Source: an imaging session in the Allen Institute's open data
# The port moves first: a motor cortex neuron driven by the machine it controls

A brain-computer interface is meant to run from neuron to machine. In this mouse it also ran the other way. One neuron in motor cortex controlled a water port, and doubled its fluorescence as the port approached. Yet on most trials where the order can be told, that burst began after the port had started to move. Typically a brief flicker in the cell's signal, largely measurement noise, nudged the port by one step. About a quarter of a second later the cell and a group of its neighbours lit up, and their burst brought the port the rest of the way.

The mouse collected 159 rewards with no measurable growth in the neuron's burst. The session shows how a cortical response to an event, once wired to the source of that event, can pass for a self-started command. Whether that response was automatic or deliberate remains open.

## The circuit and the task

The upper layers of motor cortex carry sensory signals as well as signals about movement. In other mice, a whisker deflection reaches whisker motor cortex within tens of milliseconds (Esmaeili and colleagues, PLoS Biology, 2022), and neurons in tongue and jaw motor cortex encode the direction of the lick that answers it (Mayrhofer and colleagues, Neuron, 2019). A motor cortex cell chosen to run a machine is therefore likely to be affected by what the machine does.

Here, 40 hand-picked cells were followed for 37 minutes in the primary motor cortex of a five-month-old, head-fixed female mouse. They lay 125 micrometres deep, near the top of layer 2/3, and were imaged about 19 times a second. The mouse carried the red calcium indicator jRGECO1a, whose fluorescence rises when neurons fire. She had also been injected to label noradrenaline axons, but the signals are taken here to come from cortical cell bodies. Activity is given as percentage change from each cell's resting fluorescence, and differences as percentage points.

Each of 245 trials began with a tone. Whenever one cell, the conditioned neuron, was brighter than a fixed threshold, the port advanced in steps of 0.68 millimetres, faster for brighter signals. About nine steps within ten seconds brought it to the reward position, where a lick released water. The mouse succeeded on 65% of trials.

In the published version of this task, the conditioned neuron's activity roughly doubles within 40 trials while most neighbours change little (Daie and colleagues, bioRxiv preprint, 2026). That study set the threshold at the cell's median spontaneous fluorescence. Here it lay about 60% above rest, about three times the size of the frame-to-frame noise. The port therefore stood still for seconds at a time, and its first step was a distinct event.

## The burst follows the first step

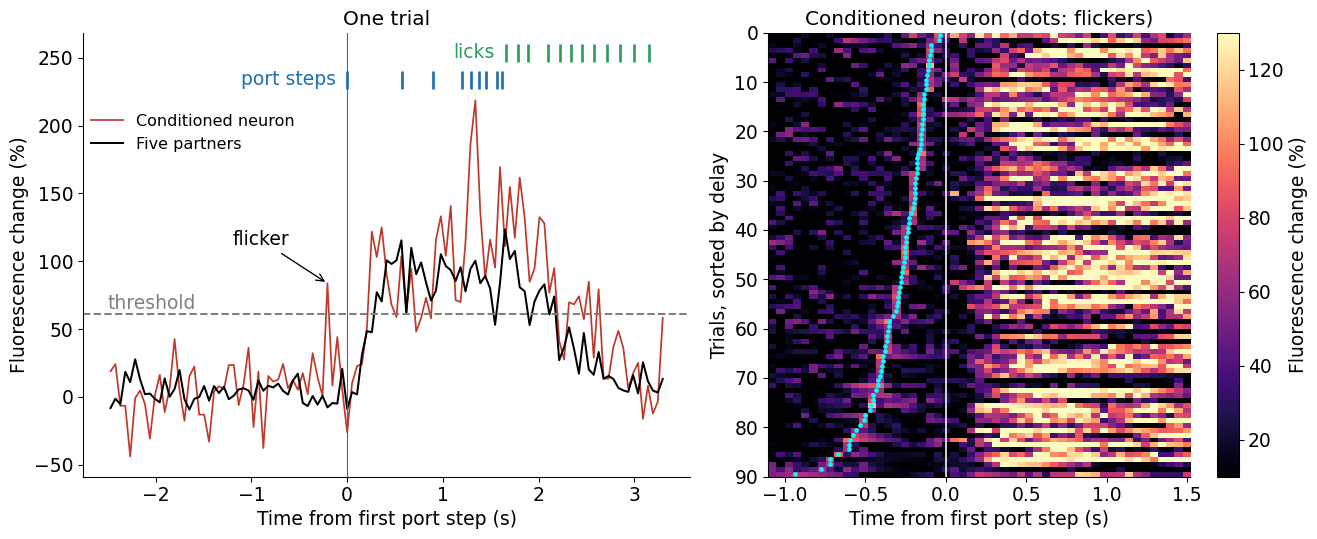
The conditioned neuron had close company. Five other cells, called its partners here, rose and fell with it, with correlations of 0.60 to 0.72. They had no direct hold on the port, so they give an independent view of when the local circuit became active. A burst below means that their average fluorescence exceeded 30%.

The port moved on 190 trials. On 131 it first moved at least 0.7 seconds after the tone, late enough to separate the two events. The partners' burst came before the step on 19 of these trials. It came in the 1.5 seconds after the step on 98, and did not appear in that time on 14. On the 59 quicker trials, too, it more often followed the step than preceded it, by 37 to 16.

On 90 of the 131 trials, the conditioned neuron had been above threshold for only one or two frames in the second before the step. Seventy of those 90 flickers led to water. On the other 41, nearly a third, the neuron did lead: it averaged 67% above rest just before the step, and climbed to 97% after it.

The equipment took a variable time to turn a flicker into a step, which allows a test of what the burst was tied to. For short, middling and long delays, typically 0.14, 0.25 and 0.46 seconds, the burst arrived 0.39, 0.61 and 0.78 seconds after the flicker. Measured from the step, it arrived at 0.26, 0.31 and 0.26 seconds. The cells kept time with the port, as the straight edge across the 90 flicker trials in the right-hand panel shows.

The port's own motion tells the same story. On successful trials it typically paused for 0.50 seconds after its first step, then gathered speed until steps came 0.09 seconds apart. The whole journey took about 1.5 seconds. The pause is about what one circuit of the loop should take: a quarter of a second for the cell to respond, and another quarter for the machine to act. The likely mechanism is positive feedback, with each step exciting the cell that commands the next. In keeping with this, later steps that ended a stall of more than a second raised the partners again, by 26 points.

## A near miss leaves the circuit quiet

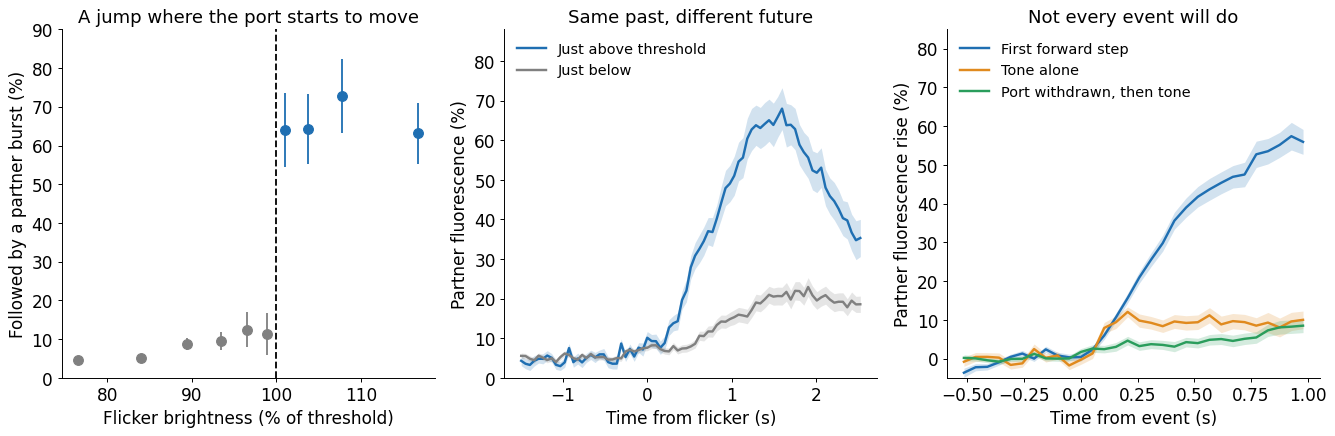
A flicker might simply be the first sign of a burst that was coming anyway. The threshold provides a natural experiment on this point. In practice the port started to move at a brightness 2% above the programmed value. Flickers just below and just above that level should be nearly identical events in the brain, but only the second kind has a consequence in the world.

Of 199 flickers that fell short by up to 7%, only 11% were followed by a partner burst about a second later. Of 61 that cleared the threshold by up to 7%, 64% were. The difference is 53 points, with a 95% confidence interval of 40 to 65. Beforehand the partners were equally quiet in both cases, at 6% above rest. The chance of the port arriving within three seconds jumped in the same way, from 17% to 64%. Much brighter flickers did no better at starting a burst than those that barely crossed. The few bursts after near misses mostly followed a later step: when no step came, only 2 of 166 near misses were followed by one.

Nothing in the cell's biology should change abruptly at a level set by the equipment. This is strong evidence that the port's step causes the burst.

The flickers themselves look mostly like noise. Those just above threshold averaged 64% above rest, while the frames immediately before and after averaged only 21% and 22%. A real calcium transient would not vanish in a twentieth of a second. Those neighbouring frames were nevertheless above the 4% typical of waiting, so a flicker was probably a chance excess of photons riding on a small real rise.

Without that spark, little happened. Of the 86 failures, 55 were idle trials in which the port never moved, and the partners burst during the wait on only three of them. Once the port had taken a single step, the mouse was rewarded on 84% of trials.

## The partners answer approach more than other events

A burst after a sudden event could be mere startle. Two other events argue against that. Between 0.2 and 0.6 seconds after the first forward step, the partners rose by 33 points, or by 24 when no second step came in that time. The start tone alone raised them by 10. Withdrawal of the port after a reward, a movement about ten times longer than a step and followed at once by the tone, raised them by only 4. The conditioned neuron showed the same ranking, at about 44, 16 and 8 points.

This preference was not shared by the whole patch of cortex. On average the other 34 cells rose more to the tone than to the step, by 9 points against 4. The two events favoured different cells.

The partners might just be less excitable after drinking. That can be only part of the explanation, because forward steps taken within 0.7 seconds of a tone that followed a reward still raised them by 21 points.

The tone and the step drove the partners similarly for the first 0.15 seconds or so. Since the cells cannot have answered the tone before it sounded, this also shows that their lag behind the step is no clock error. The tone response then levelled off while the step response kept climbing. One plausible reading is that a brief alerting input is followed by a larger drive specific to water being on its way. The mouse might hear the motor or feel the port with her whiskers; the published apparatus carries a pole for that purpose. The cells could then be signalling that sensation, the expectation of water, or a movement made in readiness to drink. This session cannot separate the three.

## The conditioned neuron is one member of a group

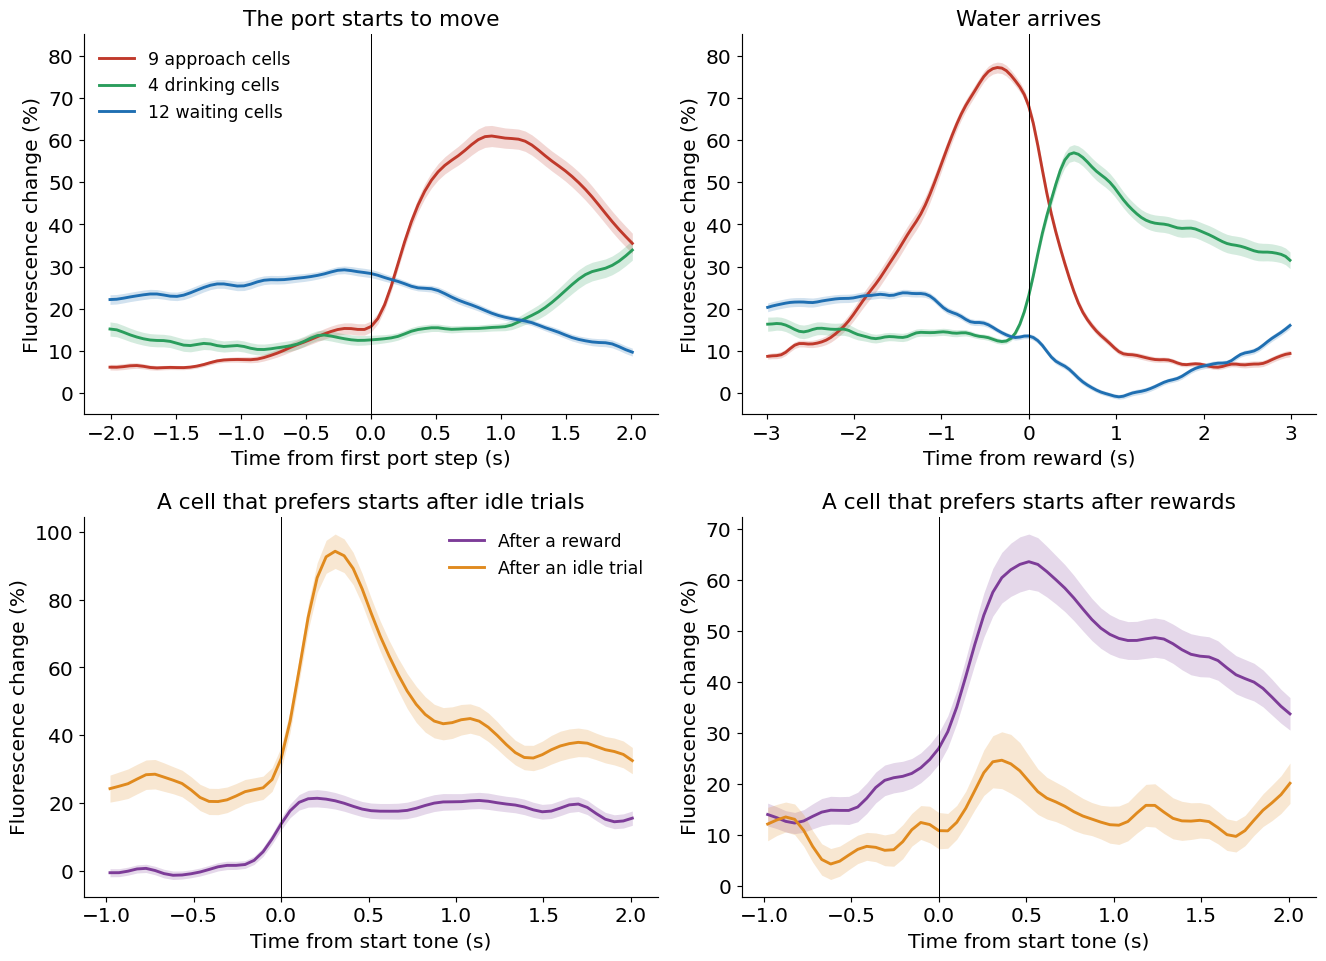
After the first step, 22 of the 40 cells brightened and 4 dimmed more than expected from randomly shifted event times. Nine, including the conditioned neuron and its partners, rose by more than 20 points. These are the approach cells in the figure. The conditioned neuron was among the strongest, at 60 points within the first second, but a partner matched it at 61.

It was not the first to respond. On trials started by a flicker, three other cells reached half their peak 0.09, 0.13 and 0.17 seconds after the step. The conditioned neuron did so at 0.25 seconds and its partners between 0.25 and 0.49 seconds. The fastest approach cell reliably led the slowest by about a quarter of a second, but the order of those in between was uncertain.

While the mouse waited, correlations between the conditioned neuron and its partners fell to between 0.08 and 0.14, or about 0.2 to 0.5 after allowing for noise. The group is thus bound most tightly by its bursts, perhaps through a shared input that arrives with the port's approach. The partners' bursts varied in size largely independently of the conditioned neuron's, so they are unlikely to be repeated views of that cell.

Movement of the brain, sampled about once a second, does not explain the onset. The tissue was typically displaced by 0.28 micrometres before the step and 0.35 in the half second after it. At moments in that half second when it was nearly still, the partners had already risen from 9% to 32%. Larger displacements began after about 0.7 seconds and reached 2.3 micrometres as licking approached, and larger late bursts did go with more movement. The body is probably involved in the later part of the response.

## Three groups divide up the trial

The approach cells peaked shortly before the water came, then fell quickly. The conditioned neuron was down by half 0.4 seconds after reward, although the mouse was still licking. Four drinking cells took over, peaking 0.4 to 0.9 seconds after reward. Two of them stayed above half their peak for about three seconds.

A third set of 12 cells was active during the wait and fell by 11 to 43 points during drinking. Only four of these waiting cells dimmed as soon as the port moved; the other eight stayed active into the approach. The patch of cortex thus passed through three states, waiting, approach and drinking, each with its own mix of active cells. Changing inputs from the face and mouth could produce this handover, perhaps sharpened by local inhibition, which was not measured.

At its height, each state was easy to read from half a second of activity, even without the conditioned neuron. On held-out trials, where guessing gives 33%, one random cell gave 56% correct, five gave 83%, ten gave 92% and all 39 gave 99%. Three well-chosen cells reached 91%. Three different cells could each, alone, tell approach from waiting more than 90% of the time. The boundaries were less sharp: with the transitions between states included, all 39 cells gave 86%.

No cell was wholly indifferent to the task, but that says little about cortex in general. The cells were hand-picked, and the weaker responses among the 15 outside these groups could be light from surrounding axons and dendrites.

## The start of a trial depends on the one before

The lower panels of the figure show that trial starts were not all alike to the waiting cells. One rose by 54 points when the tone followed an idle trial, but by 20 when it followed a reward. A second showed the same preference, 32 against 13. A third did the opposite, rising by 38 points after a reward and 12 after an idle trial. All three preferences held in both halves of the session. Two other cells responded about equally to both kinds of start.

This need not be a memory of success or failure. After an idle trial the tone breaks ten uneventful seconds, while after a reward it comes as drinking ends and the port withdraws. Indeed, after failures in which the port had moved, the first two cells rose by only 26 and 7 points, much as after a reward. They may signal reorienting, and the third the end of a drinking bout. The previous outcome had no bearing on overall success, which was 65% after a reward and 64% after a failure.

The spark did not come at random times. After a failure, first steps occurred at 0.43 per second around a second after the tone, against about 0.1 per second later in the trial. After a reward they peaked sooner, at 0.57 per second just after the tone. Four of the waiting cells were also about 7 points brighter around flickers than at other moments of the same wait. Arousal or small movements probably lift the conditioned neuron slightly, so that noise more often carries it over the line. Starting the port was therefore not pure luck.

## The loop was there from the start and did not grow

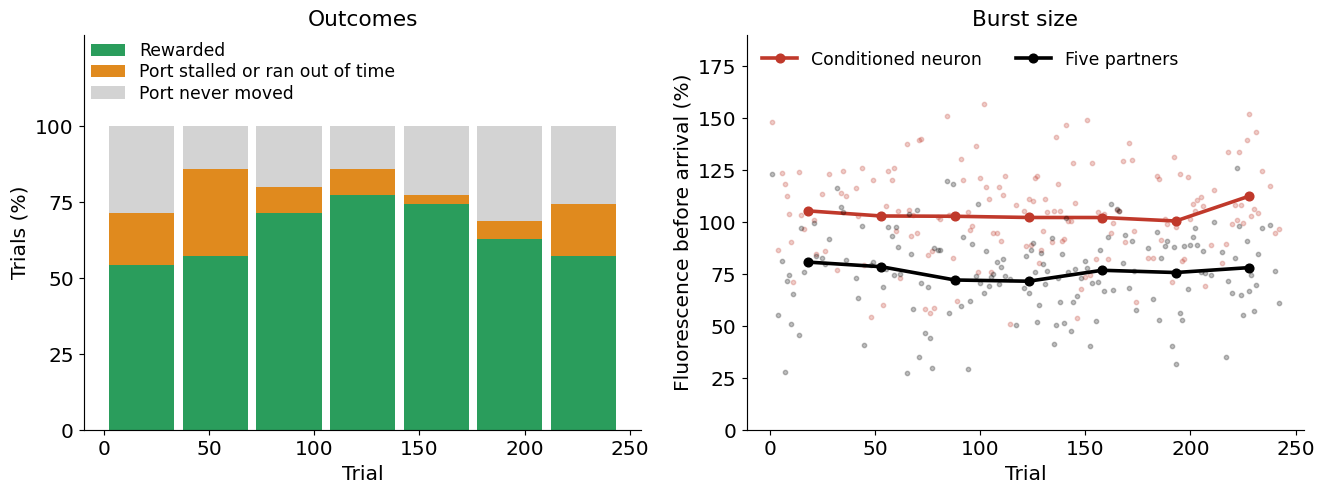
A step was followed by a burst as early as the second trial. In the final second before the port arrived, the conditioned neuron averaged 102%, 103% and 106% above rest in successive thirds of the session. That measure is partly fixed by the task, since the port arrives only when the cell is bright. But the neuron's response to the first step, counting failures as well as successes, showed no trend either.

Success ran at 59%, 74% and 62% across the thirds, a variation that could be chance. One measure did improve: once the port had started, it completed its journey on 74% of trials in the first third, then on 91% and 86%. That could be modest learning to sustain the burst. But it was one of several measures examined, and the focus drifted slightly during the first third and returned near its end. The evidence for learning is weak.

## What this session suggests

In this one mouse, the port's first step usually set off the activity that earned the reward. The conditioned neuron clearly led the port on about a third of the trials where the order can be told, but a flicker that failed to move the port was rarely followed by a burst.

How the response arose is a guess. The mouse's training history is not in the record. Earlier sessions may have taught her that a step predicts water, so that it now evokes an anticipatory response in many motor cortex cells. A neuron picked from that group would work as a controller at once, leaving little pressure to change. Alternatively, she may have learned to make a deliberate effort only when the port shows signs of responding.

Moving the port at random times, with the neuron disconnected and the face on video, would show how much of the burst is sensation and how much is action. Until then, a rise in a conditioned neuron before reward should not by itself be read as a self-started command: here it was largely a reply.

